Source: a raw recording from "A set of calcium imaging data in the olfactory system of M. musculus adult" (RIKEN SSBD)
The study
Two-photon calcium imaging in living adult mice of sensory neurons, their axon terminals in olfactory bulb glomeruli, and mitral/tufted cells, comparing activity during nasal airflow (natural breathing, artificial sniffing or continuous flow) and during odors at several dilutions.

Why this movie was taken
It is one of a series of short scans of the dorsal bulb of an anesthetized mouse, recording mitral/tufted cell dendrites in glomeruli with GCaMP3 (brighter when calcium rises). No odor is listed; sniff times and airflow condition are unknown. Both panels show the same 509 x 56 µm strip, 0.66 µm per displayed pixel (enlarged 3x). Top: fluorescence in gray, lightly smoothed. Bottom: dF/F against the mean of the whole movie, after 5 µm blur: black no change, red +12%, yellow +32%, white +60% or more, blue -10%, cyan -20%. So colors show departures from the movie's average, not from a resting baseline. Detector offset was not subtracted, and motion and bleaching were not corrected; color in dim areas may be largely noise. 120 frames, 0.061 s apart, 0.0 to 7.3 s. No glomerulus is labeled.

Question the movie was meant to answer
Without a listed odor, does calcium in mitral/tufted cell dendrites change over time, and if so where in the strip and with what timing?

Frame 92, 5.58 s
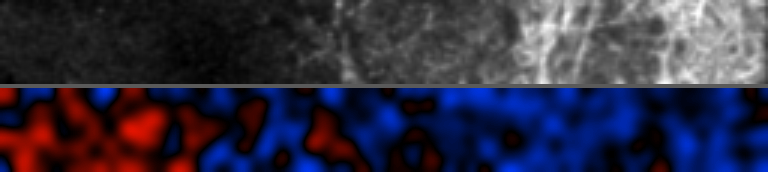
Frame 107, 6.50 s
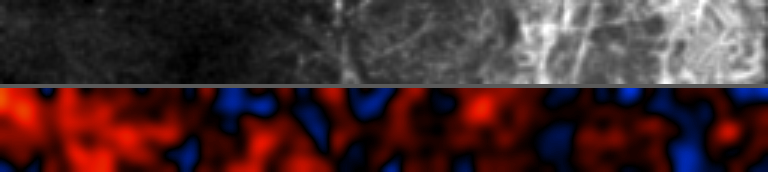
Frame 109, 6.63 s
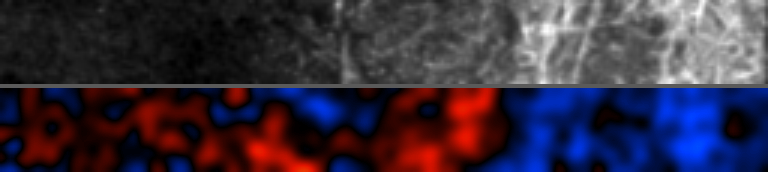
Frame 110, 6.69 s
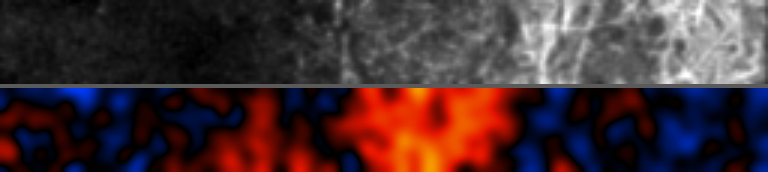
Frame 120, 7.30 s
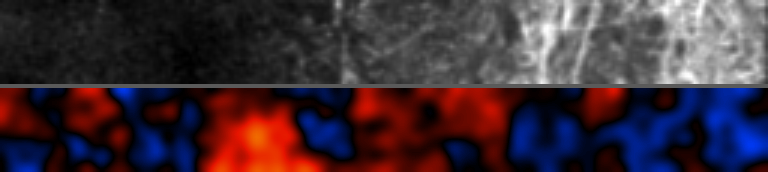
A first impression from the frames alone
One tuft fires a large, sharply bounded calcium burst that outlasts a breath-like cycle, with no listed odor. Seen: the tuft goes from about 2% above its movie average at 6.50 s to about 22% at 6.93 s and back to 4% at 7.30 s, with edges matching the tangle, while neighbours pass through peaks and troughs of their 0.37 s beat. It is the largest event in the scan, and the first frame catches a similar but smaller raised state already decaying. Known: mitral/tufted cells of one glomerulus are excited together by shared sensory input and by coupling among themselves. Inferred: a glomerulus-wide burst, spontaneous or driven by a rare sniff. Background explains breath-locked activity better than a rare burst in one glomerulus.

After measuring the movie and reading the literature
One smell-relay cluster flares alone, without listed odor
In one scan of an anesthetized mouse with no listed odor, one tangle of output-neuron dendrites brightened by about a quarter for about half a second while its neighbors kept their small regular flicker; the event is real, but it was seen in full only once and its cause was not tested.

Each glomerulus of the mouse olfactory bulb gathers the dendritic tufts of output neurons that share one kind of sensory input. The tests needed to name a cause here - an airflow trace, imaging of sensory terminals, blockers, a calcium-insensitive label - do not exist for this movie. What follows is one complete event in one tuft.

The event is real. In an anesthetized animal with no listed odor, a tuft about 86 µm wide climbs from about -5% of its movie average to +21.7% at 6.93 s and returns to +4% at the last frame. It stands 7 SD above the neighbor-corrected trace, whose maximum in frames 11-105 is 2.2 SD. It is the only one of 24 glomerulus-sized windows in three strips to exceed 8% residual change; none of the 16 in the other two strips does. All ten columns across the tuft rise together, in equal proportion in bright and dim pixels, with 3-4% change just outside.

Some measurements are less tidy. The fine pattern inside the tuft differs more from its mean than in any of eleven control blocks, and brightness correlates with an apparent shift of up to 0.23 µm. Uneven activation among fibers would do this; a slight local focus change could contribute, though the right side shows no matching change. The right edge is gradual. A similar state at the movie's start is less clean because the whole strip is raised.

The timing is not that of one ordinary beat. Neighbors flicker every 0.374 s; the tuft steps up near a trough and again near a peak, and stays above half maximum 0.49 s. The indicator may lengthen this. The beat shows no unusual cycle, but it also appears in dark areas, so it is an imperfect stand-in for breathing. The tuft's ordinary rises tend to follow it, but the stricter test gives p = 0.065.

The best reading is a synchronized calcium burst in the output-neuron dendrites of one glomerulus. Sensory, local and centrifugal triggers cannot be separated. Residual or ambient odor is a serious rival; published imaging attributes small transients to incomplete odor clearance.

Such activity is broadly expected. Ongoing glomerulus-specific calcium fluctuations without odor are in print for awake mice (PMC13116878), and glomerulus-wide depolarizations are known from slices. What remains is one sharp example in mitral/tufted-labeled dendrites under anesthesia. The probable source paper could not be opened; citing papers attribute airflow-driven mitral dendrite responses to it. A 7.3-second excerpt cannot say how rare such bursts are.

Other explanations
1. Ambient, residual or unlisted odor, or an airflow change, exciting one sensitive glomerulus. For: glomerulus-specific; near the end of the scan. Against: no odor listed; not otherwise testable. About 25%. 2. Deep breath or altered sniff alone. Against: neighbor beat amplitude 0.083-0.090 (usual 0.059-0.095) and interval 0.37-0.39 s stay ordinary; but that beat is an unverified proxy for breathing. About 10%. 3. Local focus or tissue movement, or blood-volume change. For: altered fine pattern, apparent 0.23-µm shift and its correlation with brightness. Against: tuft-shaped boundary, equal rise in all quartiles, no matching change on the right. About 8%. 4. Display or splicing: gray and color agree (r = 0.998) but derive from the same data; the multi-frame time course argues against it. Under 2%. The 5-µm blur and mean-referenced color cannot create the event, since it is present in the less-smoothed gray panel without reference to the mean; they do lower the baseline and set the quoted percentage. Averaging over the tuft could hide which fibers fire. The 7.3-s excerpt cuts the event's end and the first event's onset, so rarity cannot be judged.

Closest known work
Nearest opened: PMC13116878: awake mice, Twitch-2B two-photon; glomerulus-specific basal activity with ongoing calcium fluctuations at about 8 Hz, driven by OSN spiking, airflow and cholinergic input, suppressed by anesthesia. Same: ongoing glomerulus-wide calcium activity without odor. Differs: awake, mixed labeled elements, slower; no single burst in the passages read, and its Figure S3 was not seen. What is left as new: one sharp event in a mitral/tufted-labeled tuft under anesthesia, timed against a faster beat. PMC7378796 (opened): baseline sniff-locking of OSNs, mitral and tufted cells; averages, not a single event. PMC6597857 (opened): 9.5% of superficial tufted and no mitral cells responded to clean air; baseline fluctuates; small post-odor transients attributed to incomplete odor clearance. PMC8664379 (opened): slice; stimulating one external tufted cell occasionally evokes a glomerulus-wide long-lasting depolarization, citing Carlson 2000 (PMC6772924, not openable). PMC3166066 (opened): rat; no obvious change in temporal firing pattern or respiratory entrainment after nerve block; cites slice population bursts of mitral cells synchronized with external tufted cells. PMC3610170 (opened): GCaMP2 M/T odor responses sniff-locked under anesthesia. PMC3459005 (opened): gap-junction model of mitral synchrony.

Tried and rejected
Whole-field motion, saturation, identical consecutive frames (first registration attempt failed). Local focus change: not fully rejected. Longer breath before the event: 0.43 s by coarse timing, 0.389 s (right) and 0.414 s (left) when interpolated, the latter also seen earlier. Phase-locking of tuft rises: passes shuffle, fails rotation. Directional spread across the tuft: weak early signal on the right half, not convincing. Noise-scaled detector flags small signals in movie 03 (6.8 robust SD at frame 1, 3.8% dF), so absolute amplitude was compared. The per-cycle calculation crashed in a check and was redone in a check.

